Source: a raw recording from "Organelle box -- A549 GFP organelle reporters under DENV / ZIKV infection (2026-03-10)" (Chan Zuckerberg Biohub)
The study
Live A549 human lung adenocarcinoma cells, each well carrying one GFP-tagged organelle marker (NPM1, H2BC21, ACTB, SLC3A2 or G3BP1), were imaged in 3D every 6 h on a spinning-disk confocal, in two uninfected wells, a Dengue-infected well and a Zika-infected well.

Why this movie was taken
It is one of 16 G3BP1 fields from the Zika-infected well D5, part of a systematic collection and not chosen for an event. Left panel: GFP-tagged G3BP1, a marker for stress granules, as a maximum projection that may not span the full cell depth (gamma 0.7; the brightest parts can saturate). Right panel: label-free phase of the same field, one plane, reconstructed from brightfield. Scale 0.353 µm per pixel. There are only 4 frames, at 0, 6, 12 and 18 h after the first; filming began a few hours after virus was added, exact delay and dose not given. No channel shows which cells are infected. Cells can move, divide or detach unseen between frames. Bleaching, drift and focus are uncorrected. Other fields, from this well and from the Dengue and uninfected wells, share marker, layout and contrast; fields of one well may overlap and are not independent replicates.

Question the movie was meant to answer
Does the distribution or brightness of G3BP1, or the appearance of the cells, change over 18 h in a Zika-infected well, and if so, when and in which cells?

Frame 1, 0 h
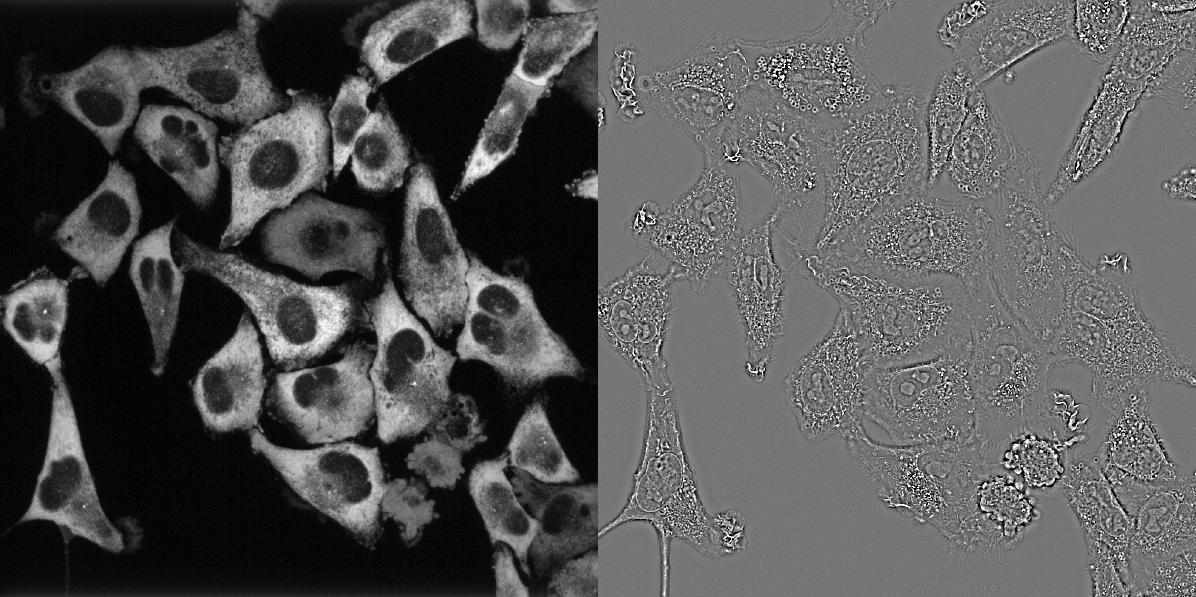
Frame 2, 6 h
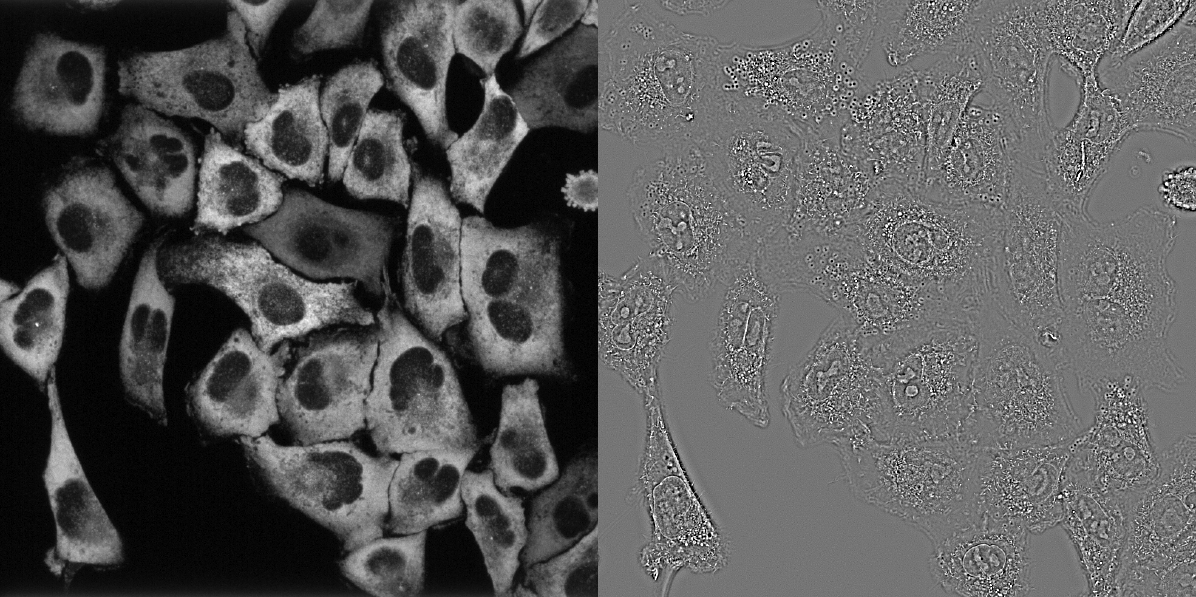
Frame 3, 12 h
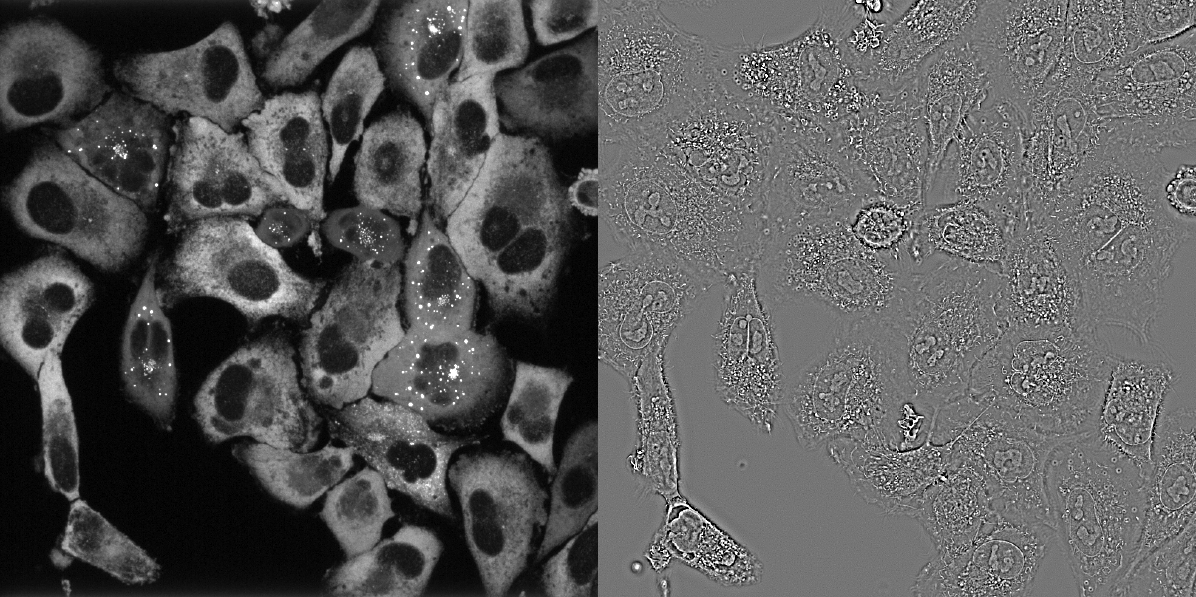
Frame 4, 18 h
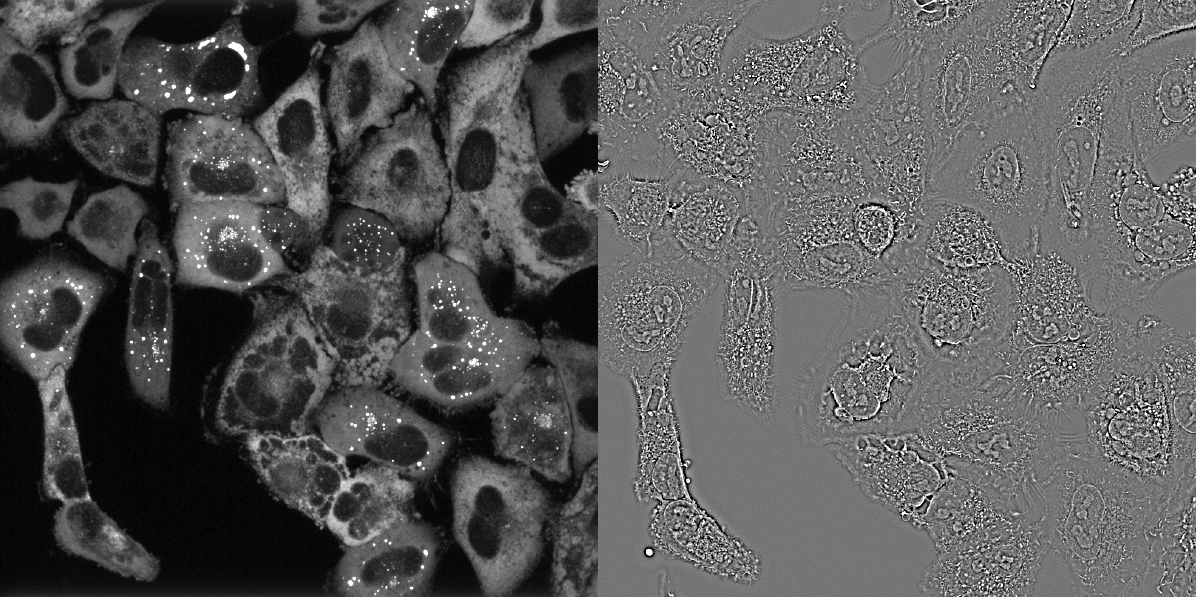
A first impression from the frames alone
G3BP1 forms thick arcs hugging the nucleus in a single cell. Most responders hold round foci near 1 µm, but this cell has large foci plus thick continuous bands following the nuclear outline. Granules fusing or clustering at the nuclear edge is one reading; a condensate wetting the nuclear envelope or perinuclear ER is another and would be unusual. Saturated display hides internal structure, so tightly packed separate granules are also possible. The cell had no such foci at 12 h, so the structure appeared within six hours.

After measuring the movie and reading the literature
Stress-granule protein forms arcs beside one nucleus
In one cell of a Zika-exposed well, the stress-granule protein G3BP1 went from evenly spread at 12 h to unusually large bodies at 18 h, two of them bands lying along the nucleus; they are probably large stress granules gathered or merged beside it, but the saturated picture cannot show whether each band is one body.

What cannot be said comes first. The display is clipped over 86-91% of each band. A simulation with the measured spot width shows that a row of touching granules, or bright ones 0.35 µm apart, can appear as one band. Projection and clipping could therefore have produced the continuity, though not the large bodies or their position in the plane. Contact with the nuclear envelope is also untested.

What is seen: in 1 cell, smooth G3BP1 at 0, 6 and 12 h gave way at 18 h to 16 bright bodies. Two are bands along the nucleus, 8.5 x 3.0 and 5.1 x 1.8 µm, with midlines 1.9 and 1.6 µm from its contour. A third, 5.1 µm long, lies about 4.7 µm away near the cell edge. So 2 of 3 elongated bodies follow the nucleus, and only about 13% of the near rim is covered. The bands vary in width.

The cell's foci are large, median 1.87 against 0.62 µm² elsewhere, and its longest band is the largest clipped body in six movies. No such band was found in the 5 other movies opened; it is 1 cell among about 30 groups of foci at 18 h. The single uninfected movie had no foci at 12 or 18 h.

Dilute perinuclear G3BP1 fell about 40%, of which some 10% is a fall seen across the field. The rest agrees with G3BP1 leaving the dilute pool. The cell stayed spread and intact, which speaks against death.

Best reading (50%, inference): large stress granules that gathered and merged in thin perinuclear cytoplasm. Perinuclear coalescence is known in arsenite-treated HeLa (PMC3216988); only the arc shape in a Zika-well A549 cell is left as new. Separate granules packed side by side are nearly as good (35%). Wetting of the nuclear envelope or perinuclear ER is the unusual reading (10%); the distant third band, 1% coverage in the closest 0.75 µm and the lack of a second cell count against it.

Cause is untested: nothing reports infection, RNase L or PKR in this cell. Absence of RNase L activation would fit its large bodies, since A549 cells make small G3BP1 bodies with RNase L and canonical granules without it, but this is a guess.

The unsaturated z-stack of this field is the decisive next look. As it stands, this is a real shape variant in one cell, of a known kind of response.

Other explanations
1. Tightly packed, separate large granules joined by blur, projection and clipping: about 35%. For: simulation reproduces single bands from touching or nearly touching granules; uneven band width; clipped grain clusters beside nuclei in other cells. Against: those clusters have visible small grains and ragged edges; these bands do not. The bodies would still be unusually large and lined up at the rim.

2. Condensate wetting the nuclear envelope or perinuclear ER, or coating a viral replication compartment: about 10%. For: 2 bands at near-constant distance (SD 0.2-0.3 µm), coverage falling with distance beyond 0.75 µm; flavivirus replication compartments are perinuclear ER clusters of 50-300 µm². Against: body C is away from the nucleus; 1% coverage in the closest 0.75 µm; 0 further cells; the GFP-poor zone left of the nucleus, a possible replication zone by inference, is not coated.

3. Dying cell with aggregated protein: about 2%. Against: spread, intact, nucleoli visible. No death marker exists.

4. Artefact (gain, spliced frame, overlying debris): about 1%. Against: neighbours normal and field mean stable, 59.8 to 58.3.

5. Lipid-droplet coats as in hepatitis C: about 2%. Bands are not rings around vesicles; phase texture under them is inconsistent.

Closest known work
Nearest: PMC3216988 (opened at passages). Same: small G3BP granules coalesce into large ones near the nucleus. Differs: arsenite or darinaparsin in HeLa, no virus, arcs along the nucleus not described. What is left as new: the arc-like arrangement in one A549 cell of a Zika well.
PMC7008361 (opened at passages and from offset): RNase L gives small spherical G3BP1 bodies in A549; RNase L-knockout cells give canonical stress granules. Differs: poly(I:C), no nuclear arcs in passages read.
PMC10830107 (opened at passages): irregular G3BP1/viral RNA condensates; stress granules in Zika and West Nile infection. No nuclear bands in passages read.
PMC6613768 (opened at passages): Zika limits stress granules and redistributes their proteins; no arcs in passages read.
PMC10754076 (opened at passages): perinuclear ER-rich Zika replication compartments; no G3BP1 in passages read.
PMC13387004 (opened at passages): G3BP1 condensates on lipid droplets in hepatitis C; rings on droplets.
PMC8177694 (opened at passages): cell-to-cell variation of the RNase L response.
PMC12050070 (not opened, abstract): worm P granules on clusters of nuclear pores.

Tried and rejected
Smooth outline as evidence of continuity: withdrawn after the simulation and width profile. Repeat search by size and elongation: other large components were bright plain cytoplasm (almost no clipped pixels) or ragged grain clusters; by local thickness A is 2.55 µm, only slightly above clipped clusters at 2.23. The same size search also picked up 5 and 1 small components in the uninfected movie at 0 and 6 h, not inspected, so "no foci" there applies only to 12 and 18 h. Phase texture under bands: no consistent sign (49 v 36, 55 v 48, 45 v 59). Bleaching: a 10% field-wide cytoplasmic fall exists and part of the 40% fall is due to it. Lipid-droplet coating not supported. A second Dengue and second uninfected well were not opened (limit). Searches 18, 28 and 35 found no match; they cover titles and abstracts only, so a figure could be missed.

